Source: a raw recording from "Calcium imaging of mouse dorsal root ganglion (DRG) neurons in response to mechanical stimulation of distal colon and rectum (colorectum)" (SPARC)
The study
The authors record DRG neurons, T12 to S1, in ganglia kept connected ex vivo to the mouse colorectum. They apply mechanical stimuli (distension, mucosal shear) and then chemical ones, to characterize colorectal sensory neurons and map where they lie.

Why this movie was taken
It is one of many recordings in the collection, not chosen for what it shows, and may be uneventful. It films the S1 ganglion of mouse 20200322 (male, 18 weeks, zymosan group). VGLUT2 sensory neurons express GCaMP6f (brighter when calcium rises); widefield. The stimulus, inferred from the file name, is probably graded colorectal distension (steps from 15 to 60 mmHg); onset times are not recorded. Only a small share of a ganglion's neurons serve the colon. Top: fluorescence as deposited, reduced in size. Bottom: same field, aligned, each spot's rise over baseline relative to its surroundings (black none, white 4%), lightly smoothed; it hides field-wide changes, and movement, focus shifts or debris can light it up. Rings or crescents during tissue shifts are probably dust on the optics. 175 frames, 0 to 34.8 s, one kept in 12 of 2100, so brief events can be missed. Scale not recorded; the record's pixel size and frame rate do not fit this file.

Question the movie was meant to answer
Do any neurons in this ganglion change their calcium signal during the recording, and if so, which and when?

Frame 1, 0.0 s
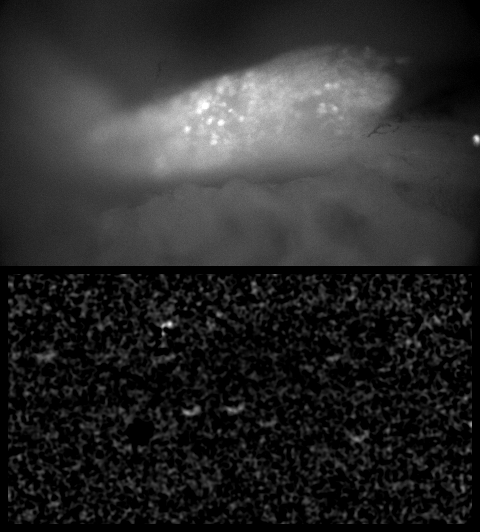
The S1 ganglion appears to be at rest: no neuron stands out as raising its calcium. The ganglion is the elongated, bright body crossing the field, packed with cell bodies of sensory neurons, with paler tissue that is probably nerve or root continuing from its tapered end. Each neuron sends one branch to the periphery and one toward the spinal cord; a few of those peripheral branches end in the colorectum. Stretch opens mechanically gated channels in such endings, and spikes travel along the axon and can invade the soma, where voltage-gated calcium channels open and GCaMP6f brightens. Distension, the probable stimulus here, would therefore reveal colon-serving neurons by a rise in their somata, and zymosan, an inflammatory agent, may have sensitized them.

About a dozen round somata shine in a cluster toward the tapered end, with a smaller, dimmer group near the blunt end. This brightness in a single frame reports resting calcium, reporter level and depth in the tissue together, so it does not show that they are firing; a few may be unhealthy cells holding high calcium. The rise map holds mostly noise, and its few brighter crescents are not soma-shaped, so they are probably dust displaced by alignment.

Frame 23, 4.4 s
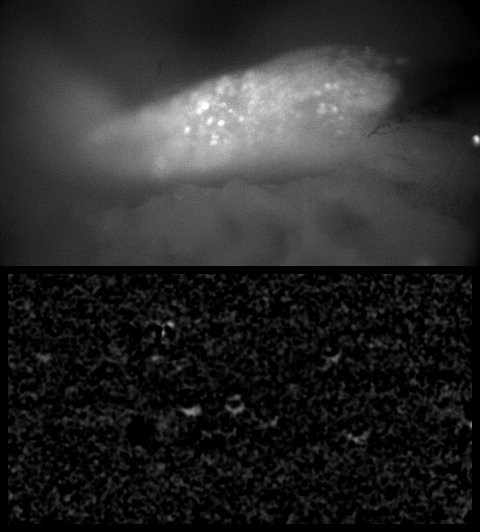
The S1 neurons stay quiet over these 4.4 s: no soma raises its calcium above the noise. The bright somata near the tapered end and the smaller group near the blunt end hold their brightness, which fits steady resting calcium or high reporter content better than bursts of firing. In other neurons a GCaMP6f signal rises within tens of milliseconds and decays over several hundred, so a sustained discharge should have shown as a round spot, though a single spike could be too small or brief to see here.

The crescents persist in the same places from the start, and one is closing into a ring, which supports displaced dust rather than calcium entering a cell.

Either the colon has not yet been stretched, or any stretch so far has not driven a detectable response in the neurons in view; without the onset time these cannot be separated.

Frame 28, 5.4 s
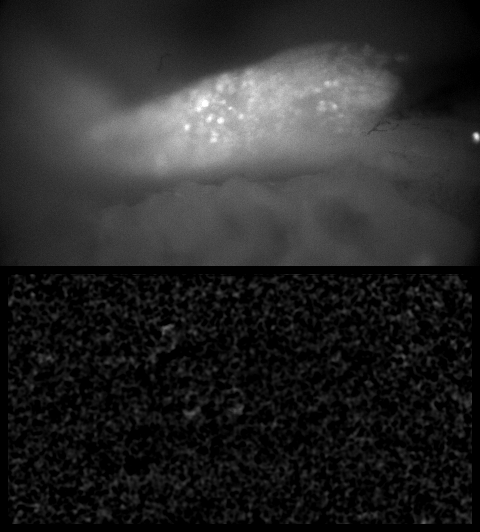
One S1 neuron begins to raise its calcium at about 5.0 s. It is a blurred, round soma near the tapered end, beside the ganglion's lower margin. After a flat first 4.6 s its fluorescence climbs about 2% above rest at 5.0 s, 4% at 5.2 s and 5% at 5.4 s. In the rise map this appears only as a dark disc filling in, because the map's baseline lies above this cell's resting level. Spikes arriving from the periphery, with calcium entering the soma through voltage-gated channels, would explain it.

The rise starts before the ganglion, the neighbouring tissue and the debris visibly shift together, mostly in the last 0.2 s, so sideways movement does not cause it. A passive pull through the attached nerve explains the shift. Activity just before a pull is what the start of a colonic stretch would give, but without a pressure record this remains a guess.

The crescents all fade with the shift, as dust on the optics should. The bright cluster and the blunt-end group hold their brightness.

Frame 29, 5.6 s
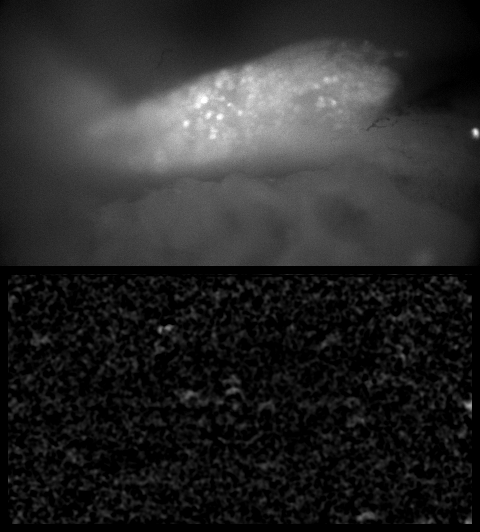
The neuron near the tapered end keeps gaining calcium, now about 6% above rest, while the S1 ganglion is carried further the same way. Its rise spans the shift without a break, so continuing spikes and calcium entry explain it better than the movement does. In the rise map it is still lost in noise, because that map's baseline is above this cell's resting level.

A second neuron may be joining. A compact spot, no wider than the sharp somata, brightens by about 3% beside the bright cluster, on its lower side toward the blunt end. One frame during a shift is weak evidence, and the thin arcs around it are dust and residual motion.

The ganglion, the neighbouring tissue and the debris move together and the bright somata keep their spacing. Somata near the blunt end look slightly crisper, so depth may be changing too. A colonic stretch pulling through the nerve would explain both the movement and the firing, though bath or chamber drift could produce the movement alone.

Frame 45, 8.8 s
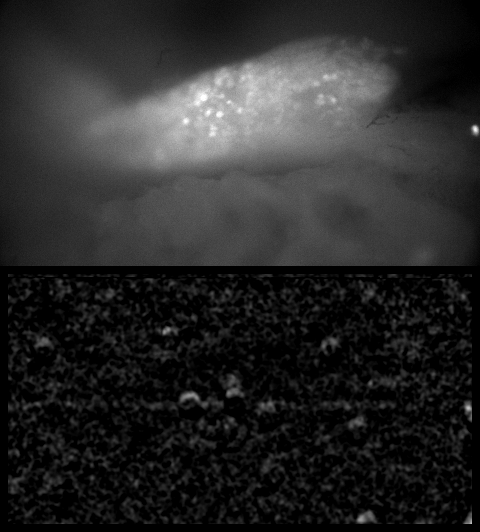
The neuron near the tapered end fires on, then its calcium sags slowly. Its fluorescence peaks about 7.5% above rest at 6.2 s, is near 6% at 8.0 s and 5% at 8.8 s, so it stays well above its level before 5.0 s. The rise map shows only the top of this, as a rounded patch near 6.2 s. In DRG somata GCaMP6f usually returns to baseline within 1 to 2 s of spiking [PMC6513768], so a decay this slow probably needs continuing, slowing spikes, as an adapting ending under held stretch would give.

A second neuron is probably active beside the bright cluster, on its lower side toward the blunt end. A compact spot of sharp-soma width brightens by 2 to 4% from 5.6 to 6.4 s, fades by 6.8 s, returns at 7.0 to 7.4 s and is gone by 7.6 s. The tissue moves little during the second rise, so brief bursts fit better than dust.

The neighbouring crescents wane and sharpen as the ganglion drifts, first back and then onward again, which is dust behaviour. Drift during a held stretch is possible, and stimulus timing is not recorded.

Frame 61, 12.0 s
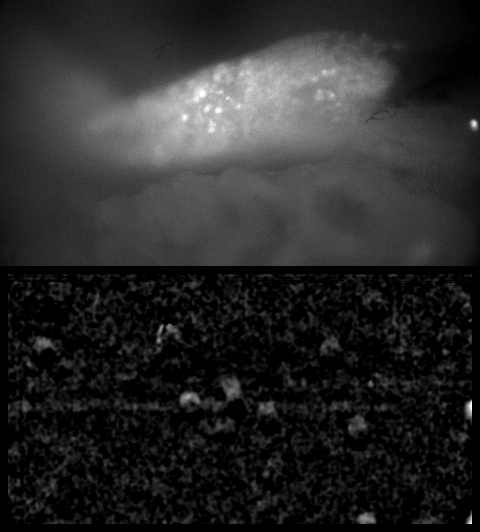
Calcium in the neuron near the tapered end keeps falling slowly, to about 3% above rest by 10.2 s, and turns up again to 5% at 12.0 s. A slowly adapting discharge that is then driven afresh would do this.

The ganglion drifts on until 10.2 s, snaps back at 10.4 s and jumps again at 12.0 s. The snap-back comes 5.0 s after the shift at 5.4 s. Published distension of this preparation used steps of 5 s [PMC6513768], so these movements probably mark one step ending and the next beginning. In a recording of the same ganglion during mucosal shear the tissue barely moves, which argues against pulsing bath flow. The neuron briefly brightens around the snap-back, but a one- or two-frame rise there could be movement.

Two small spots of sharp-soma width also brighten while the drift is slow. The one below the bright cluster, which flickered near 7 s, rises by nearly 5% at 9.8 s and is gone by 10.4 s. Another, at the cluster's tapered side, rises by about 3% from 9.2 s and fades by about 11 s. Both are probably brief firing; the crescents around them swell with displacement, as dust would. The sharp arcs at 10.4 s follow the loose fibre.

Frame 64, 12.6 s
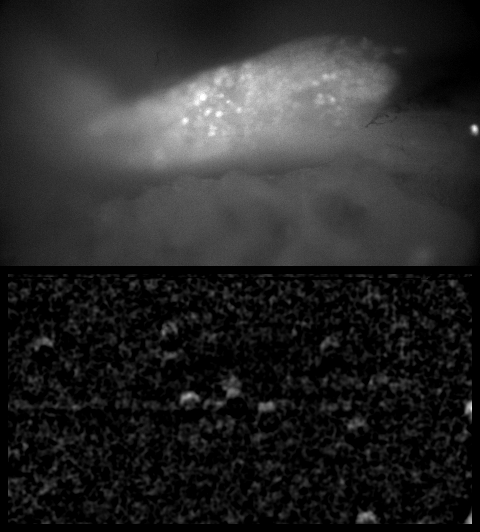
The neuron near the tapered end is driven again: its calcium climbs from about 4% above rest at 11.8 s to 5% at 12.0 s and 6% by 12.2 s, and holds there to 12.6 s. The rise follows the tissue jump at 12.0 s, as firing at the start of a second distension step would. The rise map hides it, because its baseline is above this cell's resting level.

Meanwhile the ganglion, the neighbouring tissue and the isolated bright spot beyond it slide back together, mostly in the first 0.4 s. The bright somata keep their spacing and brightness, so they are carried passively, perhaps as the stretched colon settles. The loose fibre outside the ganglion refolds as the tissue moves.

The patch beside the bright cluster shrinks during the swing, as do several crescents elsewhere, and has a dark partner next to it, as displaced dust would. The small neuron below the cluster shows no clear burst here, because dust is passing over its position.

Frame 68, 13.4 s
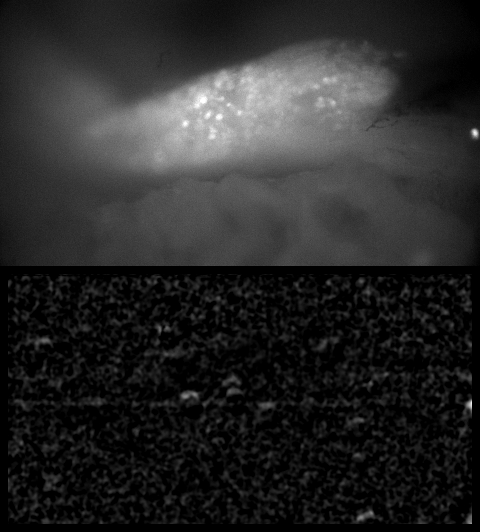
The neuron near the tapered end holds its calcium raised, at about 5.5 to 6% above rest, while the preparation drifts on slowly. Its faint diffuse patch stands out in the rise map only at 13.2 s, because that map's baseline sits close to this level; the cell itself changes little over these 0.8 s. Continuing spikes under a held stretch would keep it there, as would slow clearance after the burst at 12.0 s.

The ganglion, the paler tissue beside it and the bright spot beyond its blunt end move together in small steps. The somata keep their spacing and roughly their brightness, so the tissue is being carried passively. This glide is probably the tail of the last swing, as the colon and nerve settle.

Several crescents in the rise map, including the one outside the tapered end, weaken gradually with the drift. The pair beside the bright cluster thins but persists, with dark lower edges, as displaced dust would. No other soma shows a convincing rise.

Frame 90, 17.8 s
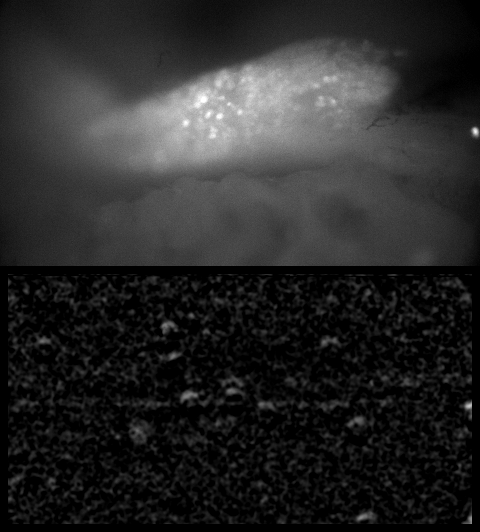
The neuron near the tapered end steps up to a stronger, steadier discharge. Its calcium sags to about 4 to 5% above rest by 15.2 s, then climbs to 7% by 15.6 s and holds near 7.5% to 17.8 s. The rise map shows this climb as a soma-sized, rounded patch, faint at 15.6 s and clear by 16.4 s. GCaMP6f in DRG somata usually recovers within 1 to 2 s [PMC6513768], so repeated spikes are probably keeping calcium entering. The blurred outline suggests a cell below focus, or several neighbours.

The climb comes while the tissue only creeps, so no jump explains it. It also comes midway between tissue jumps, so it is probably not a new stretch but an ending recruited further, or firing faster, as the hold continues.

A tissue shift at 16.8 to 17.0 s comes about 5 s after the one at 12.0 s and probably marks the end of that step. The cell's calcium does not fall with it, so the discharge outlasts the stretch or clears slowly. The bright cluster somata stay quiet. Sharp new arcs outside the upper margin follow the loose fibre.

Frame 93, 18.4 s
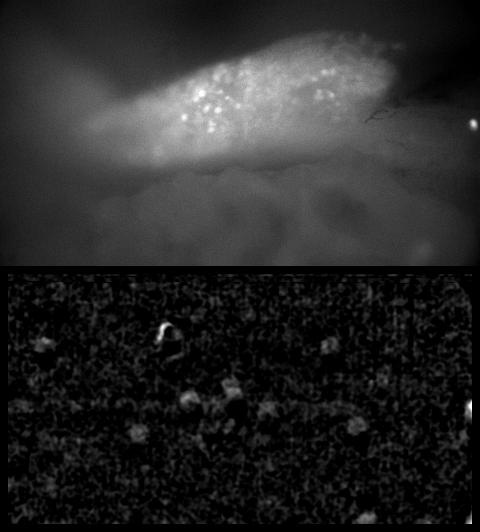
The neuron near the tapered end keeps its calcium about 7 to 8% above rest as the S1 ganglion is pulled again. The tissue barely moves until 18.2 s, then the ganglion, its neighbouring tissue and the isolated bright spot jump together by 18.4 s, the largest jump so far. The jumps at 5.4, 12.0 and 18.4 s are about 6.5 s apart, as repeated 5 s distension steps with short gaps would be, so a third step probably begins here. The neuron shows no extra rise beyond noise. It may already be firing near its limit, or its indicator may be changing little at this calcium level.

The jump turns several crescents, including some outside the ganglion, into rounded patches of similar size, so a round outline alone is weak evidence for firing. Timing still favours a neuron: those patches grow with the jump, while its rise does not. At nearly the same displacement at 12.0 s this cell was about 3% dimmer, so position does not set its brightness.

Faint spots below the bright cluster appear only with the jump, so residual motion explains them better than calcium entry.

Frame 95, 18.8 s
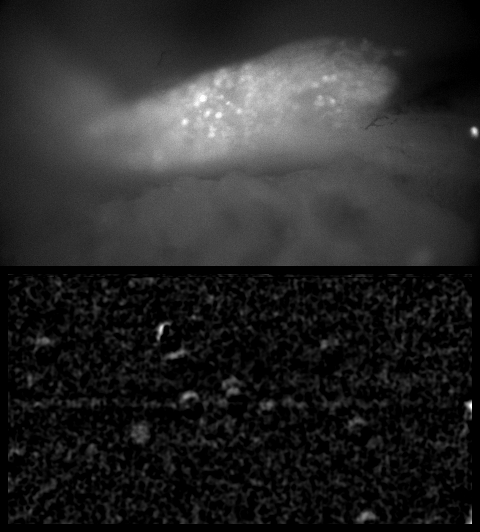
The neuron near the tapered end is probably still active, with calcium in its soma staying about 8% above rest while the tissue swings under it. The ganglion, the neighbouring tissue and the isolated bright spot slide back together, mostly in the first 0.2 s, then slow. The bright somata keep their spacing and roughly their brightness, so they are carried passively, probably as the colon and nerve settle after the pull at 18.4 s.

This movement helps separate the candidates. The rounded patches that grew with the last jump thin back into arcs, as displaced dust would, and the faint spots below the bright cluster are lost. The neuron's rise stays in place and stays round, only a little more diffuse, which strengthens the case for firing.

Calcium held at this level since 15.6 s suggests continuing spikes, because GCaMP6f would otherwise recover within a second or two. A held colonic stretch could drive them, but no pressure record proves it. No other soma joins it.

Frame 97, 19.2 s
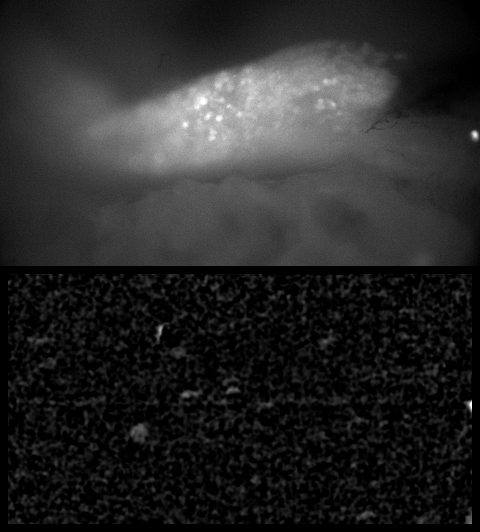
The neuron near the tapered end still holds raised calcium, at about 7 to 8% above rest through these 0.4 s. Meanwhile the ganglion, its neighbouring tissue and the isolated bright spot slide together in small steps, and most dust crescents thin or fade. That the rise outlasts them again favours calcium in a cell over displaced dust.

The cell has now been above its resting level for about 14 s, and on this plateau for more than 3 s with little decay. GCaMP6f in a DRG soma usually recovers within 1 to 2 s [PMC6513768], so spikes are probably continuing. Muscular afferents of the pelvic nerve adapt slowly to maintained distension [PMC6288476], which would fit, as would spontaneous discharge. Some faint round cell bodies near the ganglion's lower margin also look crisper, suggesting a small depth change that could sharpen this spot without more calcium entering.

The bright cluster and the blunt-end group show no convincing response. Weak patches near the fading arcs stay close to noise, so no further neuron has been recruited detectably.

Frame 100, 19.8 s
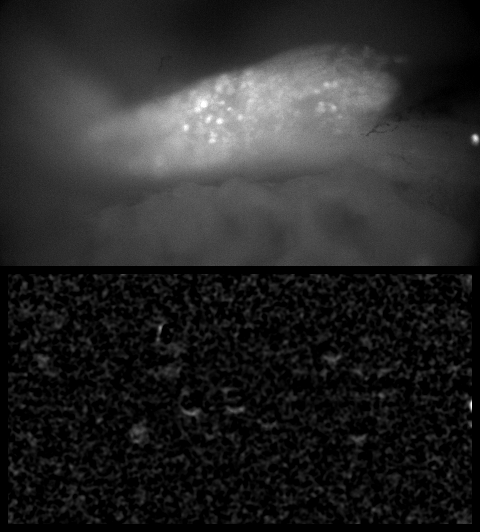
The neuron near the tapered end holds its calcium, at about 7 to 7.5% above rest throughout. It looks patchier in the rise map by 19.8 s, but the change is within noise, so its firing is probably not slowing.

Meanwhile the ganglion, its neighbouring tissue and the isolated bright spot glide together in small, even steps, with the bright somata keeping their spacing, so the neurons are carried passively. The arcs beside the bright cluster flip from their upper to their lower edges, passing through faint rings at 19.4 to 19.6 s. This is what fixed dust should do as the tissue slides past its average position, and not what calcium entry would do. The neuron's spot neither flips nor hollows out, and it remains clear at 19.4 s when the arcs are weak, which further separates it from dust. Sustained spikes remain the better explanation.

New weak patches toward the blunt end are arc-like and appear with the flip, so they are not firing cells. The small neuron below the bright cluster stays quiet.

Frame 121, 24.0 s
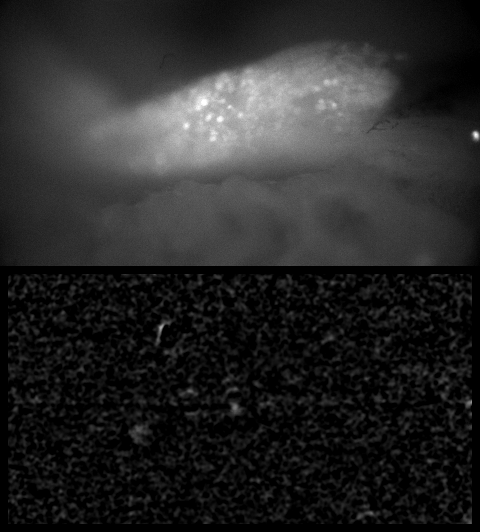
The neuron near the tapered end keeps its calcium raised through these 4.2 s, near 7% above rest, with no steady decay. It has been above rest for about 19 s, so repeated spikes are probably refilling the soma. By about 20 to 22 s the tissue lies where it lay before 5.0 s, and there the cell is plainly brighter than at rest, so sideways movement cannot explain the difference. A slowly adapting ending under held colonic stretch could do this, as could ongoing spontaneous firing.

The small neuron below the bright cluster, on the side toward the blunt end, probably fires again. Its soma-sized spot flickers up by 2 to 4% from 21.4 to 23.2 s, dips at 23.4 s and rises again to about 3% at 24.0 s. It overlaps a dust crescent, but at 24.0 s it stays compact and bright as the crescents collapse, which favours a cell.

The ganglion drifts only slightly until 23.2 s, then a small backward step at 23.4 s is followed by a swing the other way. That step comes 5.0 s after the jump at 18.4 s and probably ends the third stretch. The large neuron does not fall with it.

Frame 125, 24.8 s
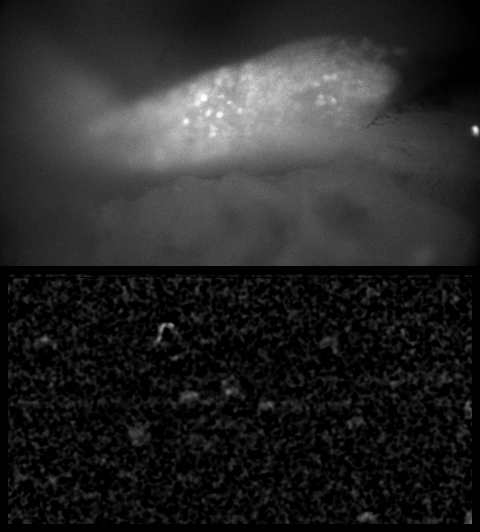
The neuron near the tapered end keeps its calcium near 7% above rest across these 0.8 s. Its patch looks strongest near 24.2 s and fainter later, but the change is within noise, so its spiking need not be slowing.

The small neuron below the bright cluster finishes a brief burst: its compact spot fades from about 3% at 24.0 s to nothing by 24.4 s. Loss within about half a second suits GCaMP6f after a few spikes, and the spot sits in the same place in the tissue as its earlier flickers. The separate arc that thickens above it moves as dust does.

The ganglion, the neighbouring tissue and the isolated bright spot swing together, mostly in the last 0.2 s, while the bright somata keep their spacing, so they are carried passively. The sudden pull at 24.8 s comes 6.4 s after the one at 18.4 s, so it probably begins a fourth distension step. The large neuron does not rise with it.

The loose fibre outside the ganglion refolds from a streak into a hook, so its bright signal is movement, not calcium.

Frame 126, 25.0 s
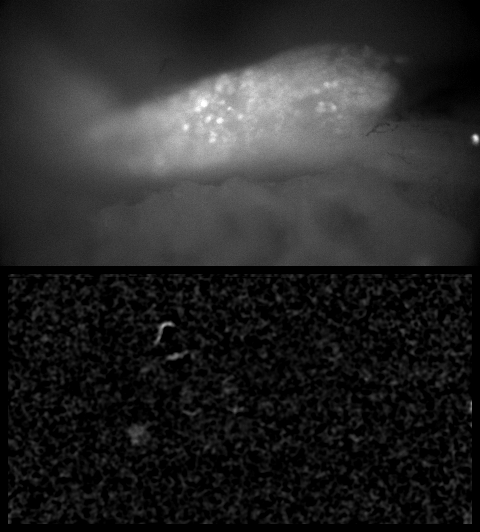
The neuron near the tapered end still holds raised calcium, 7 to 8% above rest. Its soma-sized rise keeps its place and strength through one of the fastest jumps, in which the ganglion, its neighbouring tissue and the isolated bright spot all slide back together within 0.2 s. The bright somata keep their spacing and show no matching rise, so they are carried passively, probably as the colon and nerve settle after the pull at 24.8 s.

The jump separates this cell from dust unusually well. The patches beside the bright cluster, toward the blunt end and outside the ganglion nearly all collapse, leaving this neuron as the only clear rounded rise. Spikes are probably still refilling its calcium about 20 s after it first rose and more than 9 s after the plateau began. Blunt-end somata look slightly crisper, so depth may have shifted; that the rise did not change with it weakens a focus explanation without excluding it.

The loose fibre's sharp hook persists and a new thin streak appears at the upper margin, both too narrow to be somata. The small neuron below the bright cluster shows no clear burst.

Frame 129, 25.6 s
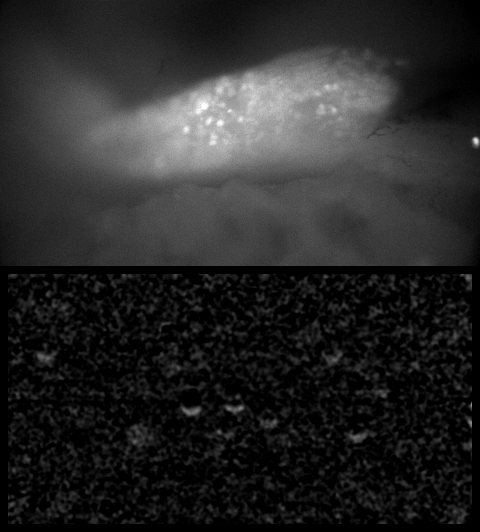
The neuron near the tapered end holds its calcium, near 7% above rest, about 20 s after it first rose. Its rounded patch becomes fainter and more diffuse in the rise map by 25.6 s, but the cell itself, followed as it moves, does not dim. The tapered end moves less than the rest of the ganglion, so aligning the whole field smears this spot. Spikes are therefore probably continuing without slowing.

The ganglion, neighbouring tissue and isolated bright spot slide together throughout and are still moving at 25.6 s. The bright somata keep their spacing without a matching rise, so the pull of the stretched colon through the nerve is probably carrying them. Crescents return together beside the bright cluster, toward the blunt end and outside the ganglion, all along their lower edges, the clearest with a dark hollow above. This shared geometry fits fixed dust, not several neurons recruited at once.

The loose fibre's hook fades almost completely, as a moving fibre could. No second neuron convincingly responds in these 0.6 s.

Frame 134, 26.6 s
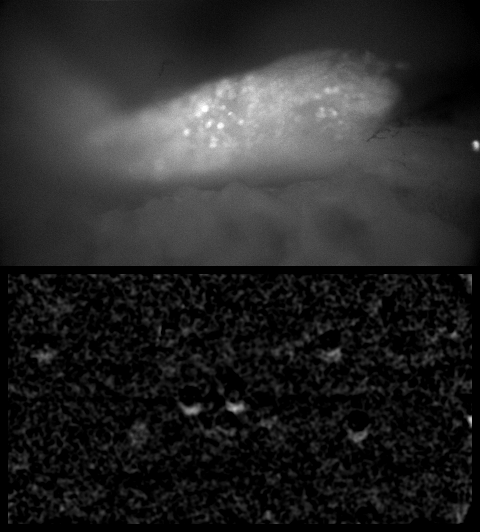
The neuron near the tapered end keeps its calcium near 7% above rest, about 21 s after its first rise. Its patch narrows and looks faint in the rise map at 26.6 s, but the cell followed in place varies only within noise, so its discharge is probably not slowing yet.

The small neuron below the bright cluster probably resumes firing. A soma-sized spot at its position in the tissue brightens by nearly 3% at 26.2 s and over 4% at 26.6 s, after being at baseline at 26.0 s. It overlaps a thickening dust crescent, and the tissue is drifting, so this interval alone does not prove it. If it fires, a deeper or longer pull on the colon could be recruiting it.

The ganglion, neighbouring tissue and isolated bright spot drift together in small steps while the bright somata keep their spacing, so a held or growing pull is probably carrying them. As they drift, the crescents strengthen and dark hollows open above several of them, most clearly toward the blunt end from 26.2 s. Paired gain and loss there fits displaced dust rather than calcium entry.

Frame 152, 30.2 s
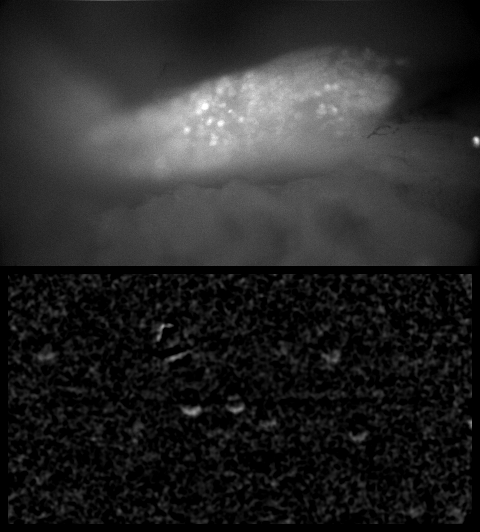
The small neuron below the bright cluster fires its strongest burst while the neuron near the tapered end keeps its plateau. The small cell's calcium flickers between about 2 and 6% above rest from 26.8 to 28.4 s, peaks near 8.5% at 28.8 s and falls to 2.5% by 29.6 s and to baseline by 30.2 s. From 27.4 to 29.4 s the tissue is almost still, so neither movement nor fixed dust explains a compact, soma-sized spot that rises and decays within a second. Repeated spikes summing in the soma do, and a stretch held for several seconds could drive them.

The neuron near the tapered end stays near 7% above rest to 29.6 s and eases only slightly, to 6.6%, by 30.2 s. Its patch fades in the rise map mainly because that end moves differently from the rest. The tissue starts to shift at 29.8 s, 5.0 s after the pull at 24.8 s, so the fourth stretch has probably ended. Both cells drop around this time, which fits release.

A faint patch near the upper margin from 27.2 to 28.4 s is too dim to count. The streaks at 30.2 s follow the loose fibre and the ganglion's edge.

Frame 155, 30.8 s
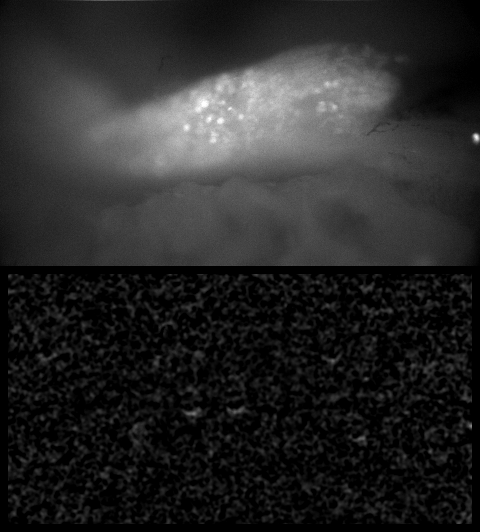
The neuron near the tapered end of the S1 ganglion still holds most of its calcium, about 6 to 7% above rest, only slightly below its plateau. Its patch is hard to tell from noise in the rise map, because that map's baseline lies well above this cell's level before 5.0 s. If the colon has been released, the soma is either still firing or clearing calcium much more slowly than the 1 to 2 s usual for GCaMP6f in DRG somata [PMC6513768].

The small neuron below the bright cluster is quiet, at or slightly below its resting level, so its burst has ended. Two cells on the same ganglion therefore behave differently after the probable release, one recovering at once and one not.

The ganglion, its neighbouring tissue and the isolated bright spot glide back together in small steps, with the bright somata keeping their spacing. A relaxing colon and nerve could carry them this way. The crescents beside the bright cluster and toward the blunt end thin together, and the loose fibre's streak fades, as moving dust and fibre would. No other neuron convincingly responds.

